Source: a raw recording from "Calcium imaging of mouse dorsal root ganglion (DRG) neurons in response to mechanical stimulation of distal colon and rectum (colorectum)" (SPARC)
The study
The authors image whole dorsal root ganglia (DRG), ex vivo and still connected to the colorectum, to find which sensory neurons respond to mechanical and chemical stimuli there and where they lie.

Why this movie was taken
It is one of many recordings made across ganglia, mice and stimuli, not chosen for what it shows. It films the L6 DRG of a male mouse (26.4 weeks, zymosan group; the treatment is not described). VGLUT2 sensory neurons express the calcium sensor GCaMP6f (brighter when calcium rises). The file name suggests graded colorectal distension, 15 to 60 mmHg; onset times are not recorded. "Lyr1" may mean a focal layer. Only a small share of the neurons serve the colon. Top: widefield fluorescence, reduced in size. Bottom: the same field, aligned, showing each spot's rise over baseline relative to its surroundings (black none, white 9%), lightly smoothed. It hides field-wide changes; movement, focus shifts or debris can light it up, and rings or crescents are probably dust. 175 frames, one in 12 of 2100, cover about 35 s (timing inferred from this mouse's other recordings), so brief events can be missed. Scale unknown.

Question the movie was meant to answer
Do any neurons in this ganglion change their calcium signal during the stimulus, and if so where and when?

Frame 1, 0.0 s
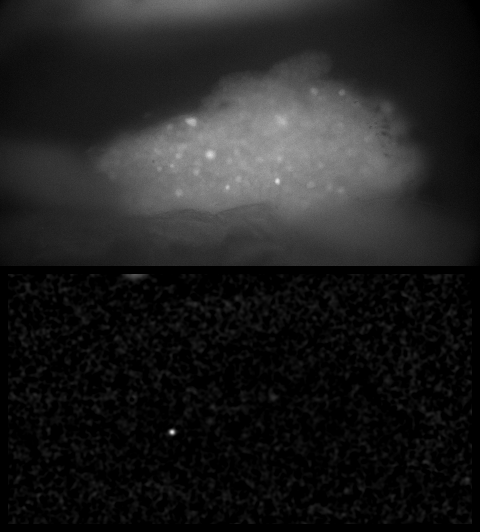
This dorsal root ganglion houses the cell bodies of sensory neurons whose axons run from peripheral tissue to the spinal cord. Only a minority supply the colorectum. When the gut wall stretches, mechanically gated channels in colonic endings depolarise the axon and trigger spikes. Spikes that invade the soma open voltage-gated calcium channels, and GCaMP6f in VGLUT2 neurons reports the calcium rise. The probable graded distension tests which cells are recruited, and whether they respond at low pressure or only at pressures in the noxious range. Zymosan is often used to inflame the colon and sensitise such afferents, but its use here is not described.

The ganglion is largely quiet now. Scattered somata stand out steadily above a diffuse glow of out-of-focus cells and fibres; their brightness alone probably reflects indicator level, resting calcium or depth, not firing. One small neuron toward the tapered end is the exception: its calcium signal is already well above its own baseline, although it is inconspicuous in the raw image. It may be spontaneously active, recovering from earlier firing or already driven by the gut; without an onset time, one frame cannot decide. The faint patch at the upper edge lies outside the ganglion, so it is not a neuronal response.

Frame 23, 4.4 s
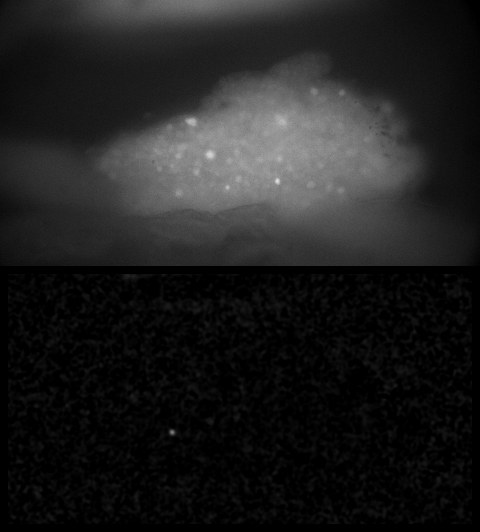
The one strongly active neuron, near the ganglion's tapered end, is now clearing calcium from its soma faster than calcium enters. Its signal stays near its peak for about a second, then declines smoothly to roughly half that level without a new peak, with a time constant near 5 s. This favours recovery from activity that began before the recording and weakens the idea of a response still building, although firing at a falling rate would look similar. GCaMP6f usually releases calcium within about a second, so the slow decline probably reflects the cell itself: pumps in the plasma membrane and ER extruding or storing calcium, with mitochondria slowly returning what they took up. Photobleaching of this one spot is a less likely alternative.

A small soma in the lower central ganglion also fires briefly: its calcium jumps within about 0.4 s, peaks near 0.6 s and is mostly cleared by 2 s. That fast rise and decay fits one spike or a short burst, and shows how quickly a modest load can be cleared here.

No other neuron shows a sustained rise, so nothing yet suggests that distension is recruiting afferents in this ganglion. Either the stimulus has not started or no cell in focus responds to the present pressure.

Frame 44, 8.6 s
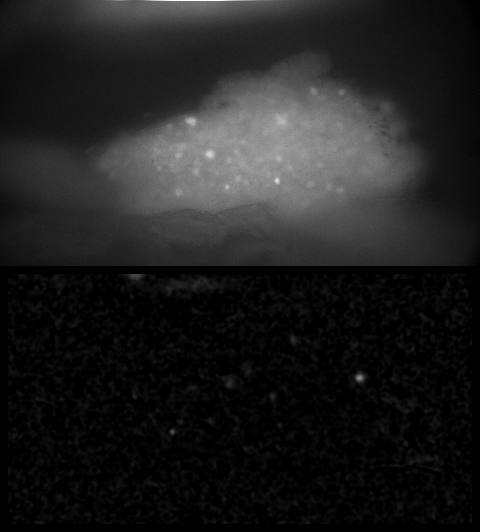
Several neurons now become active within about two seconds of each other, the first sign of recruitment here. A soma near the ganglion's blunt end, opposite the first cell, is faint from about 6.4 s and climbs unevenly to a peak near 8.4 s. A close pair below the upper lobe also brightens, one member from 6.2 s and the other more slowly. A rise spread over two seconds suggests a spike train adding calcium faster than pumps remove it, rather than one spike, which GCaMP6f would report as a quick jump and decay. In two other distension recordings of this ganglion the blunt-end soma also rises between about 7 and 9 s, which favours a timed gut stimulus.

The first neuron, still clearing calcium, fires again: its signal jumps by about half at 5.8-6.2 s, then resumes its decline. The lower central soma gives another brief transient near 6.5 s. The tissue shifts slightly at 6.0 s, just before these rises, which could be distension tugging on the preparation. Resting somata keep their contrast meanwhile, so movement or focus alone would not readily light these few compact spots. A diffuse central patch remains too weak to count.

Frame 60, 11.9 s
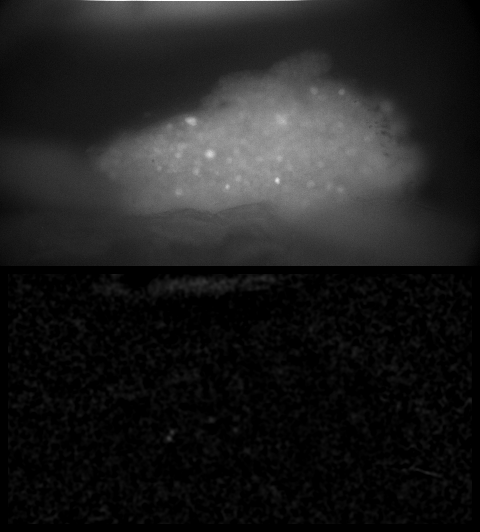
The blunt-end neuron and the pair below the upper lobe stop firing and clear their calcium. The blunt-end signal halves by 9.1 s, partly recovers by 10.1 s, then falls from about 10.9 s and is gone by 11.7 s; one member of the pair fades with it, while the other had already dropped by 10 s. Their activity has lasted roughly 5 s. That matches the 5 s pressure steps this kind of ex vivo colorectal preparation has used (15, 30, 45 and 60 mmHg; PMC6513768), so a first, low-pressure step ending is a plausible reason for the shared loss. Clearance within about a second is fast but realistic for a modest load: the lower central soma gives another brief transient at 10.3-11.3 s and decays at a similar rate. Resting somata keep steady contrast throughout, which argues against a focus change.

The first neuron remains only faintly raised, consistent with nearly complete calcium recovery. A spot beside it brightens briefly near 8.9, 10.3 and 11.9 s, each time rising fast and fading within about a second. It is probably a neighbouring soma firing short bursts on its own schedule.

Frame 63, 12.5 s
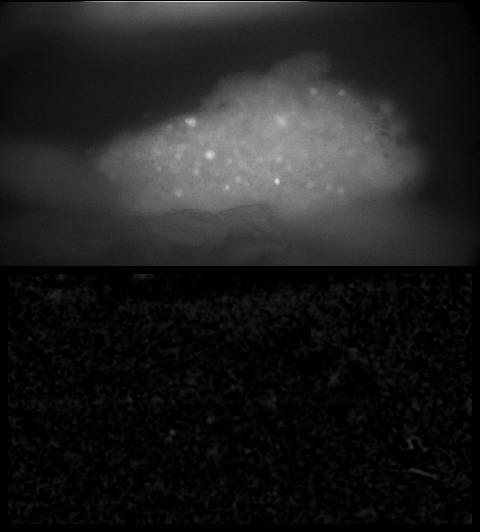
The ganglion is quiet again: no neuron shows a calcium rise that builds from frame to frame, so whatever drove the blunt-end group is not acting on it now. This would suit an interval between pressure steps.

Near the tapered end, the neighbour of the first neuron peaks at about 12.1 s and loses half its signal by 12.5 s, as after a short burst. The first neuron itself hardly changes and stays faintly raised, which fits a soma whose pumps are slowly removing the last of its calcium load.

A weak, diffuse patch between the upper lobe and the blunt end appears around 12.3 s and spreads out by 12.5 s. It is barely above the background flicker and arises while the preparation shifts slightly, so it could be movement or a deep soma firing weakly, and I would not count it.

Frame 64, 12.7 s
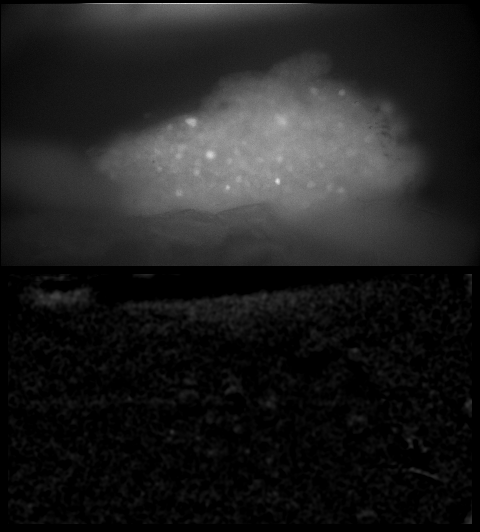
The ganglion moves abruptly here, but no neuron clearly joins in. Correcting for that displacement shifts the image border by a larger step than before, and the blurred tissue beyond the ganglion brightens in a broad band at the same moment. Several faint arcs also appear together across the upper and central ganglion. A soma filling with calcium should brighten as a compact disc and keep building, so these one-sided arcs fit displaced edges or dust better than firing cells.

The movement itself may be informative. The ganglion is still tethered to the colorectum, so a pressure step or a colonic contraction could tug on it through the nerve; drift or a bump to the bath would look the same. If this is distension, any recruited soma should show calcium that rises and persists once the tissue settles.

The first neuron's faint residual point is essentially unchanged, so the disturbance has not visibly driven it to fire again.

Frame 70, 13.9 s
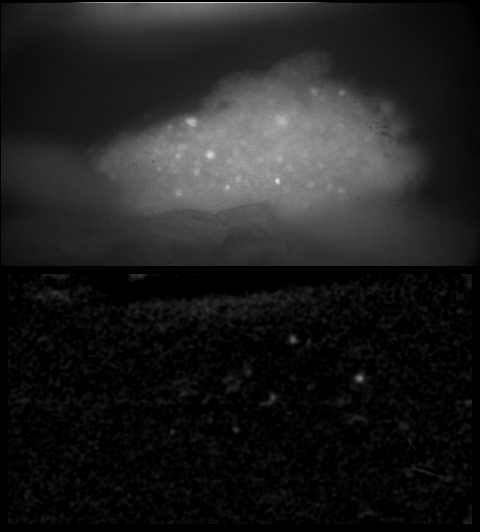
The same group of afferents is recruited a second time as the tissue settles. One member of the pair below the upper lobe rises from about 12.9 s and the blunt-end neuron from 13.1 s, and both keep building to 13.9 s; the other member of the pair rises more weakly. They were silent for about a second and a half before this. Return of the same cells at a fixed interval fits a second pressure step, and in two other distension recordings of this ganglion the blunt-end neuron becomes active again at 13-14.5 s. A tug on the nerve could excite the same axons, but the arcs and the band outside the ganglion fade while these spots grow, so displacement does not explain them.

Two other cells behave differently. A small mid-ganglion soma brightens from about 12.9 s, peaks near 13.3-13.5 s and fades by 13.9 s, and a weaker central spot peaks at about 13.5 s. Such brief rises fit short bursts cleared soon after, although the central spot lies among arcs and may be partly residual misalignment.

The first neuron stays faint and is not re-recruited.

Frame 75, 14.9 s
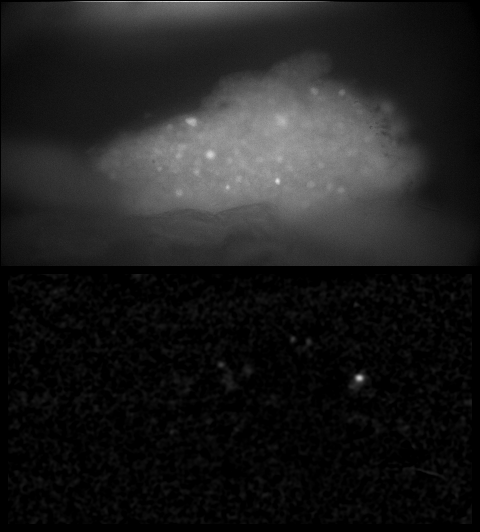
The neuron toward the blunt end keeps accumulating calcium after the tissue has largely settled, so it is probably still firing and taking in calcium faster than its pumps remove it. Its compact signal strengthens from 13.9 to 14.9 s and passes the peak it reached near 8.4 s, while the band outside the ganglion fades, which argues against displacement as the cause. A stronger response the second time would fit a higher pressure, but there is no pressure trace. A weaker glow beside it may be scattered light or a neighbouring soma. Firing held for over a second would suit a slowly adapting afferent under maintained stretch.

The pair below the upper lobe stays active but becomes more equal: its brighter member drops from 14.1 s while its partner holds. The central spot fades, and the mid-ganglion soma gives a second small rise near 14.4 s before fading. A small soma at the upper margin of the central ganglion begins to brighten from about 14.1 s and is clear by 14.9 s, so the active set is still growing.

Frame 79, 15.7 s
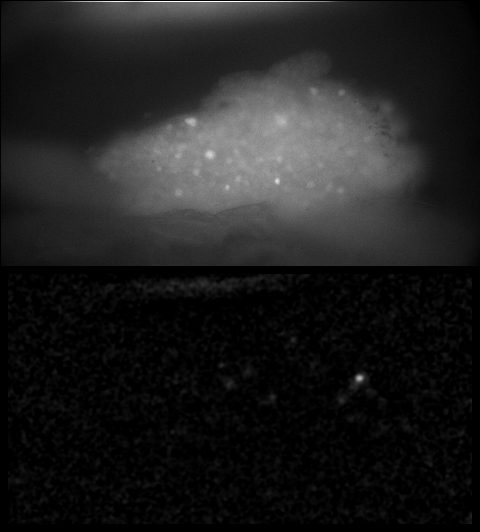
The neuron toward the blunt end has reached a plateau: its signal peaks at about 15.1 s, then slips slightly by 15.7 s while staying compact and clearly raised. Calcium entry and clearance are probably close to balanced. This cell lost most of a smaller load in under a second near 11 s, so a plateau here more likely reflects continued firing, perhaps at a slowly adapting rate under held stretch, than one burst clearing slowly. Weak arms of signal appear beside the soma from 15.5 s, and they could be neighbouring cells or displaced tissue edges.

The soma at the upper margin peaks near 15.1 s and starts to fade. A faint central spot rises between 15.1 and 15.5 s, then weakens. The pair below the upper lobe fades unevenly, one member nearly gone by 15.7 s. A band outside the ganglion brightens at 15.5-15.7 s, so the tissue is shifting a little, but resting somata keep their contrast and the blunt-end signal barely follows it.

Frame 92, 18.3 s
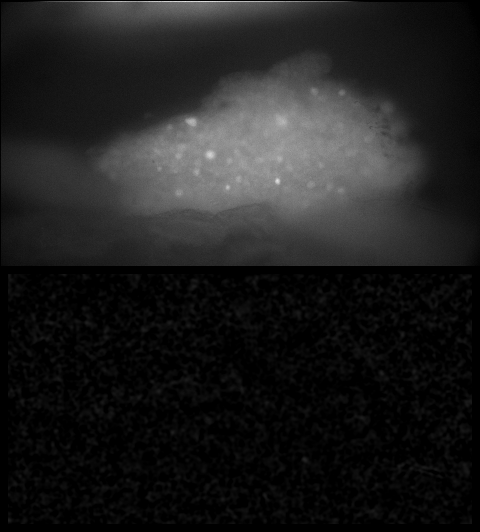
The neuron toward the blunt end now stops firing and clears its calcium: its signal holds high until about 16.5 s, falls by 16.9 s and is lost by 18.1 s. The pair below the upper lobe and the upper-margin soma fade over the same period, ending a second active phase of about 5 s. A pressure step ending would silence stretch-sensitive afferents together in this way. Resting somata keep steady contrast, and the band outside the ganglion still glows at 17.9 s after the soma has almost gone, so a change of focus or tissue position is an unlikely cause. Clearance within about 1.5 s is plausible for GCaMP6f after a modest calcium load.

The lower central soma fires on its own schedule. It shows a brief rise near 16.2 s, dips by 16.9 s, peaks higher around 17.4 s and then decays. Two separate bursts, one of them while the group is losing calcium, suggest that this cell is not held by the same drive.

By 18.3 s the ganglion is almost quiet again.

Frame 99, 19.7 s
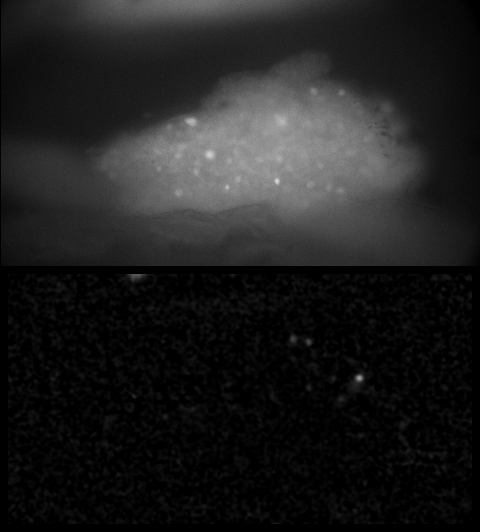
The blunt-end group is recruited a third time, about a second after it cleared its calcium. The ganglion is quiet until 18.9 s. The blunt-end neuron is faint at 19.1 s and strengthens through 19.7 s, so calcium is entering faster than pumps remove it. The pair below the upper lobe joins within 0.2-0.4 s and also builds, with a weak glow beside the blunt-end cell. The lower central soma is silent. Near the tapered end a small spot becomes just detectable at 19.5-19.7 s.

Onsets near 6.5, 13 and 19 s are about 6 s apart, with active phases of about 5 s. That matches a staircase of 5 s distension steps as used in this type of preparation (PMC6513768), and in two other distension recordings of this ganglion the blunt-end cell and one of the pair are also active from 19.5-20.5 s. Most of the brightest resting somata do not change, so a repeated focus shift is an unlikely explanation. A tug on their axons by the moving preparation remains possible. Distension is therefore the likely drive, although no pressure trace confirms it.

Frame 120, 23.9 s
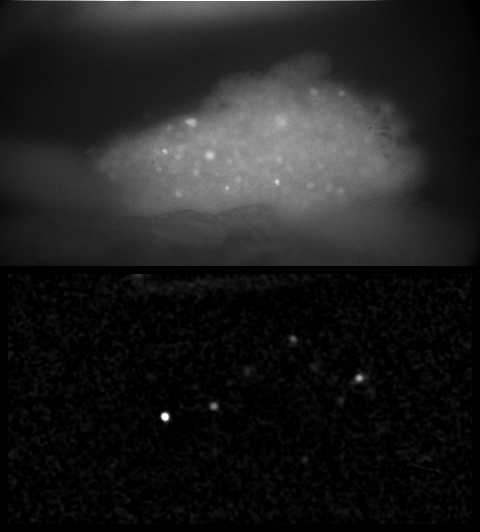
A neuron toward the tapered end is now firing strongly, the largest response so far. Its soma is barely detectable at 19.7 s, clear by 20.1 s and near the display limit by 21.1 s, becoming a distinct bright point even in the raw image. Its local brightness there doubles again between about 21 and 23.9 s, so calcium is still accumulating and the spikes have not stopped. It lies about 17 display pixels from the first neuron, several times the width of either spot, so it is a neighbour and not the first cell re-recruited. It starts within about half a second of the third recruitment of the blunt-end group, so it may be a higher-threshold afferent; coincidence is also possible.

A central cell joins later, from about 21.7 s, and persists after the arcs near it vanish, so it too is probably responding. The lower central soma shows two brief rises, near 21.7 and 23.2 s. The neuron toward the blunt end is strongest at about 21.3 s and eases afterward while staying high. In the pair below the upper lobe one member persists and the other fades by 23.9 s.

The tissue shifts again at 23.9 s without yet abolishing these signals.

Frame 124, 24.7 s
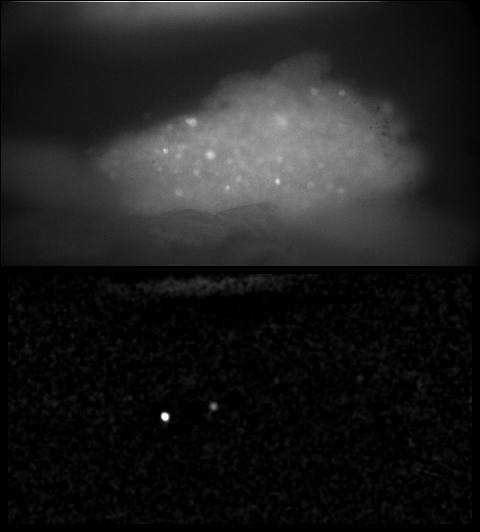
The blunt-end group stops together for the third time, while two other neurons keep their calcium high. The blunt-end neuron fades smoothly from 23.9 s and is barely detectable by 24.7 s, and the remaining cell below the upper lobe is lost over the same interval. Their third active phase has again lasted about 5 s, so the end of a shared gut drive is the simplest cause, and GCaMP6f can follow a modest load cleared this quickly. The band outside the ganglion brightens meanwhile, but resting somata do not dim, so a focus or position shift is unlikely to have removed these signals.

The soma toward the tapered end stays at the display limit, and the central cell holds a steady, moderate level. Both are probably still firing, or their calcium load is clearing slowly. They are not silenced with the blunt-end group. That could mean after-discharge outlasting the stimulus, a different stimulus sensitivity, or spontaneous firing that only happened to begin during the third phase.

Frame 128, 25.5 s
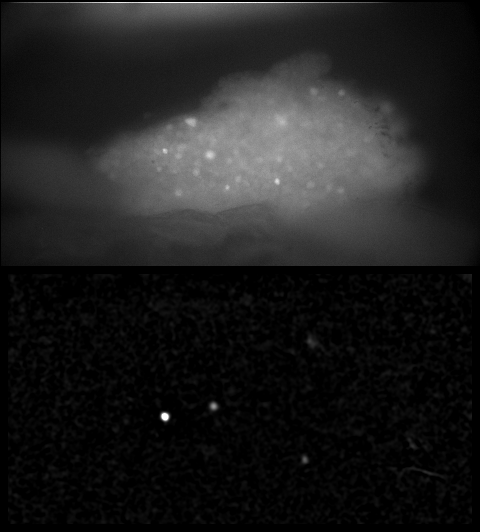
The neurons near the tapered end and in the centre keep their calcium high through another tissue shift, which strengthens the case that both are genuinely active. The first stays at the display limit with its raw brightness steady, and the central soma rises modestly while the band outside the ganglion fades away by 25.5 s. Calcium entry in the central cell therefore exceeds its clearance, so it is probably still firing.

The lower central soma fires again: faint at 24.9 s, it peaks near 25.3 s and begins to decay by 25.5 s. Its brief rises recur at irregular intervals, before, during and between the active phases of the blunt-end group, so it is more likely spontaneously active than driven by stretch.

The neuron toward the blunt end does not return as the band fades, which favours real calcium clearance over displacement. Below the upper lobe a diffuse patch grows slowly at the position of one member of the pair; it may be that cell starting to fire or residual movement. The curved line near the blunt end more likely tracks movement.

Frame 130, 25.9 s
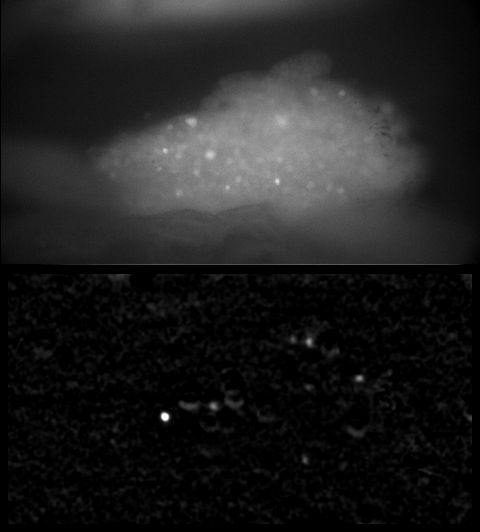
The blunt-end group is recruited a fourth time, about a second after its last signal faded. The blunt-end soma is absent at 25.5 s, visible at 25.7 s and clear by 25.9 s. Below the upper lobe the diffuse patch sharpens into a compact spot with a weaker partner, the same pair as before.

These cells have now brightened together from about 6.5, 13, 19 and 25.6 s, which fits the four pressures of a 15-60 mmHg staircase. In two other distension recordings of this ganglion the blunt-end cell and one of the pair also switch on at 26-26.6 s. The tissue moves most at this step: arcs appear across the centre at 25.7 s, as would be expected if the strongest distension tugs hardest on the preparation. The arcs were almost absent during the first two recruitments, when the blunt-end cell already responded, so they do not account for its signal.

The soma toward the tapered end stays at the display limit. The central and lower central cells persist, the central one slightly dimmer, so this step has not clearly re-excited them.

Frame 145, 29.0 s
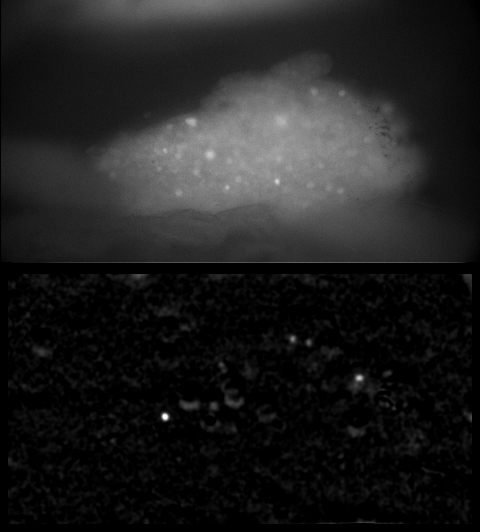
The blunt-end group holds its fourth response while the strong tapered-end neuron begins to recover. The blunt-end soma builds to about 26.6 s and stays high to 29.0 s, probably firing steadily under maintained drive. The pair below the upper lobe gives its largest response yet, and its second member weakens from about 28.4 s. The arcs stay nearly constant throughout, so one common displacement cannot explain these different courses.

The neuron toward the tapered end is now clearing calcium. Its signal still reaches the display limit, but the saturated core shrinks steadily from about 27 s and its raw contrast falls by nearly half by 29.0 s. Extrusion and uptake therefore probably exceed entry, as expected if firing has slowed. The decline takes seconds, like the first neuron's early recovery, which suits a large calcium load. It begins while the blunt-end group is still active, so the two do not share one drive throughout.

The central cell also fades gradually. The lower central soma gives one more transient, peaking near 26.4 s on top of the last, and is nearly gone by 28.2 s. A soma at the upper margin starts to brighten again at 28.6-29.0 s.

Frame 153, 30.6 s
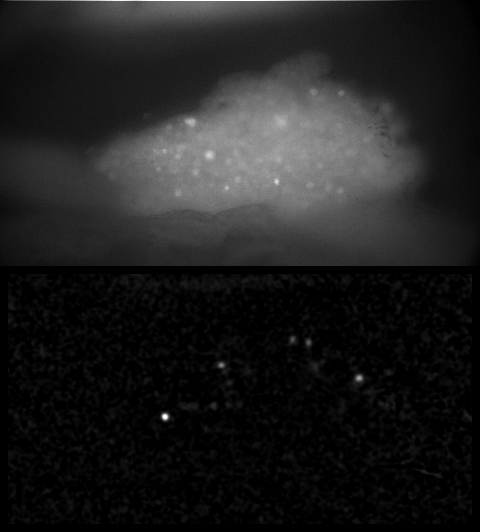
The small soma near the upper margin of the central ganglion is active again. It had a weaker episode near 15 s; now its calcium climbs from a faint signal at 29.0 s to a peak at about 30.4 s and eases slightly by 30.6 s. The rise comes before the tissue shifts again at 30.4-30.6 s, so that shift did not trigger it. Repeated spikes probably add calcium faster than the cell clears it. It starts well into the fourth active phase of the blunt-end group, so it does not follow the same timing.

The shift also separates cells from artefact: the arcs fall sharply while this soma, the pair below the upper lobe and the neuron toward the blunt end persist. The blunt-end cell dims modestly, probably firing less, and the pair's brighter member weakens toward its partner.

The neuron toward the tapered end pauses in its recovery. Its signal dips until about 29.4 s, recovers partly by 30.2 s and dips again, in the raw image as well as the map. A few extra spikes are the likeliest reason.

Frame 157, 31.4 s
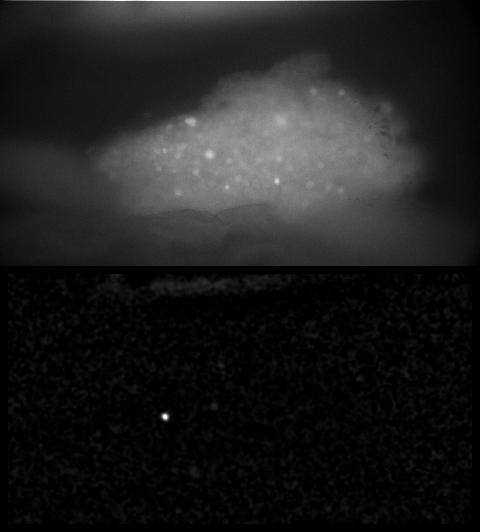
The blunt-end group falls silent for the fourth time. The neuron toward the blunt end and the pair below the upper lobe fade smoothly from about 30.4 s; the pair is essentially gone by 31.2 s and the blunt-end cell barely detectable by 31.4 s. Most of this loss precedes the band that brightens outside the ganglion at 31.2-31.4 s, and resting somata do not dim with it. Pumps could clear modest loads this fast once firing stops.

Similar group losses occurred near 11, 17.5 and 24.5 s. Four active phases of about 5 s with gaps of about 1.5 s fit a four-step distension staircase better than slow focus drift. Colonic contractions are less likely if the bath held nifedipine, as in an earlier study with this type of preparation (PMC6513768), but the bath is not stated here.

The upper-margin soma fades at the same time, though it rose late, so it may also lose a gut drive or simply end its own burst. The neuron toward the tapered end escapes the common fade, still firing intermittently or slowly clearing a large calcium load.

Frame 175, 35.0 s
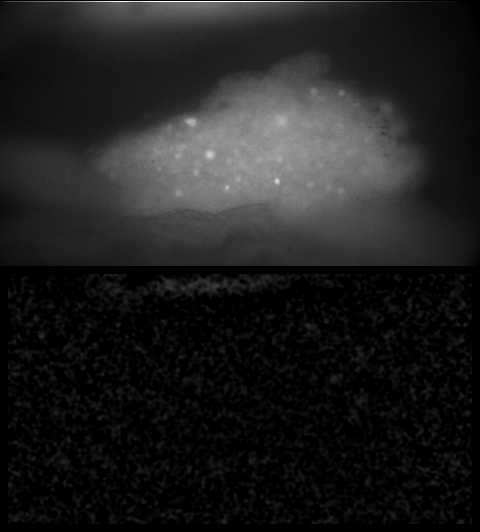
The neuron toward the tapered end finally clears its calcium, ending a response that began near 19.7 s. Its soma drops below the display limit by 32.0 s, dims to 32.6 s, rebounds partly at 33.0-33.2 s, then fades by 35.0 s. A few extra spikes could explain the rebound; the soma at the upper margin peaks at the same moment, but resting somata do not brighten with them, so a focus change is less likely. The lower central soma gives one more brief transient near 32.5 s.

The upper-margin soma recovers from its near-loss at 31.4 s and fades by 35.0 s. A spot between the upper lobe and the blunt end brightens from about 32.4 s, peaks near 34.2 s and is doubtful at 35.0 s. Arcs near the blunt end at 34.4 s point to movement again.

The blunt-end neuron and the pair stay silent to the end, with no fifth recruitment although the preparation continues to shift. That absence fits a finished four-step staircase. They are the best candidates for distension-sensitive afferents. The tapered-end and central cells clearly changed their calcium, but their timing ties them to the gut only weakly.

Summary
DRG neurons carry signals from peripheral tissue to the spinal cord. When spikes invade a soma, calcium enters through voltage-gated channels and GCaMP6f brightens; pumps and organelles then remove the calcium. Most of this ganglion stayed quiet, including the somata that look brightest at rest. A neuron near the blunt end and a close pair below the upper lobe switched on and off together four times, at about 6.5-11.5, 13-18, 19-24.5 and 25.5-31 s, then stayed silent. Phases of about 5 s match the four 5 s pressure steps used in this type of preparation (PMC6513768). The largest signal came from a tapered-end soma, rising from 19.7 s, near the display limit from 21.1 s and largely cleared by 35.0 s. A central cell was active from about 21.7 s and faded over the next ten seconds. Another small tapered-end neuron began with raised calcium and recovered over about 15 s, with one brief re-firing at 6 s. The lower central soma fired about ten brief, irregular transients.

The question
Yes, several neurons changed their calcium. The best candidates for distension responders are the blunt-end neuron and the pair below the upper lobe. The blunt-end cell, and more variably the pair, repeat stepped activity at nearly the same times in two other distension recordings of this ganglion. Resting somata barely changed, and the blunt-end cell responded fully before the large displacement arcs of the fourth phase, so movement or focus does not explain it. It was also active, more weakly and irregularly, in one of the shear recordings, so it may not be selective for distension. The strong tapered-end soma and the central cell are certain calcium changes, but they outlasted the third phase and were not seen in the two other distension recordings, taken at other presumed focal layers. Without a pressure trace the steps are inferred, and no cell is proven to be a colonic afferent.

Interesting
1. The blunt-end cell was already active in the first phase and rose further in the next two, from about 5% to 10% in local contrast, before levelling off. If the phases are 15-60 mmHg steps, it behaves like a low-threshold afferent that encodes pressure and saturates. My confidence is moderate. Recording pressure with the images and varying step order would test it.

2. The tapered-end soma began with the third phase but stayed raised for over 10 s, through the gap before the fourth. This could be a high-threshold afferent with after-discharge, slow clearance of a large calcium load, or chance spontaneous firing. Its cause is unknown. Repeated steps at one focal plane with simultaneous axonal recording would separate these.

3. The lower central soma's transients came before, during and between phases, and it fires irregularly in shear recordings too, so it is probably spontaneously active. Whether the zymosan group has more such cells than saline controls could be tested by counting transients without any stimulus, and blocking the nerve would show whether the spikes arise in the periphery.

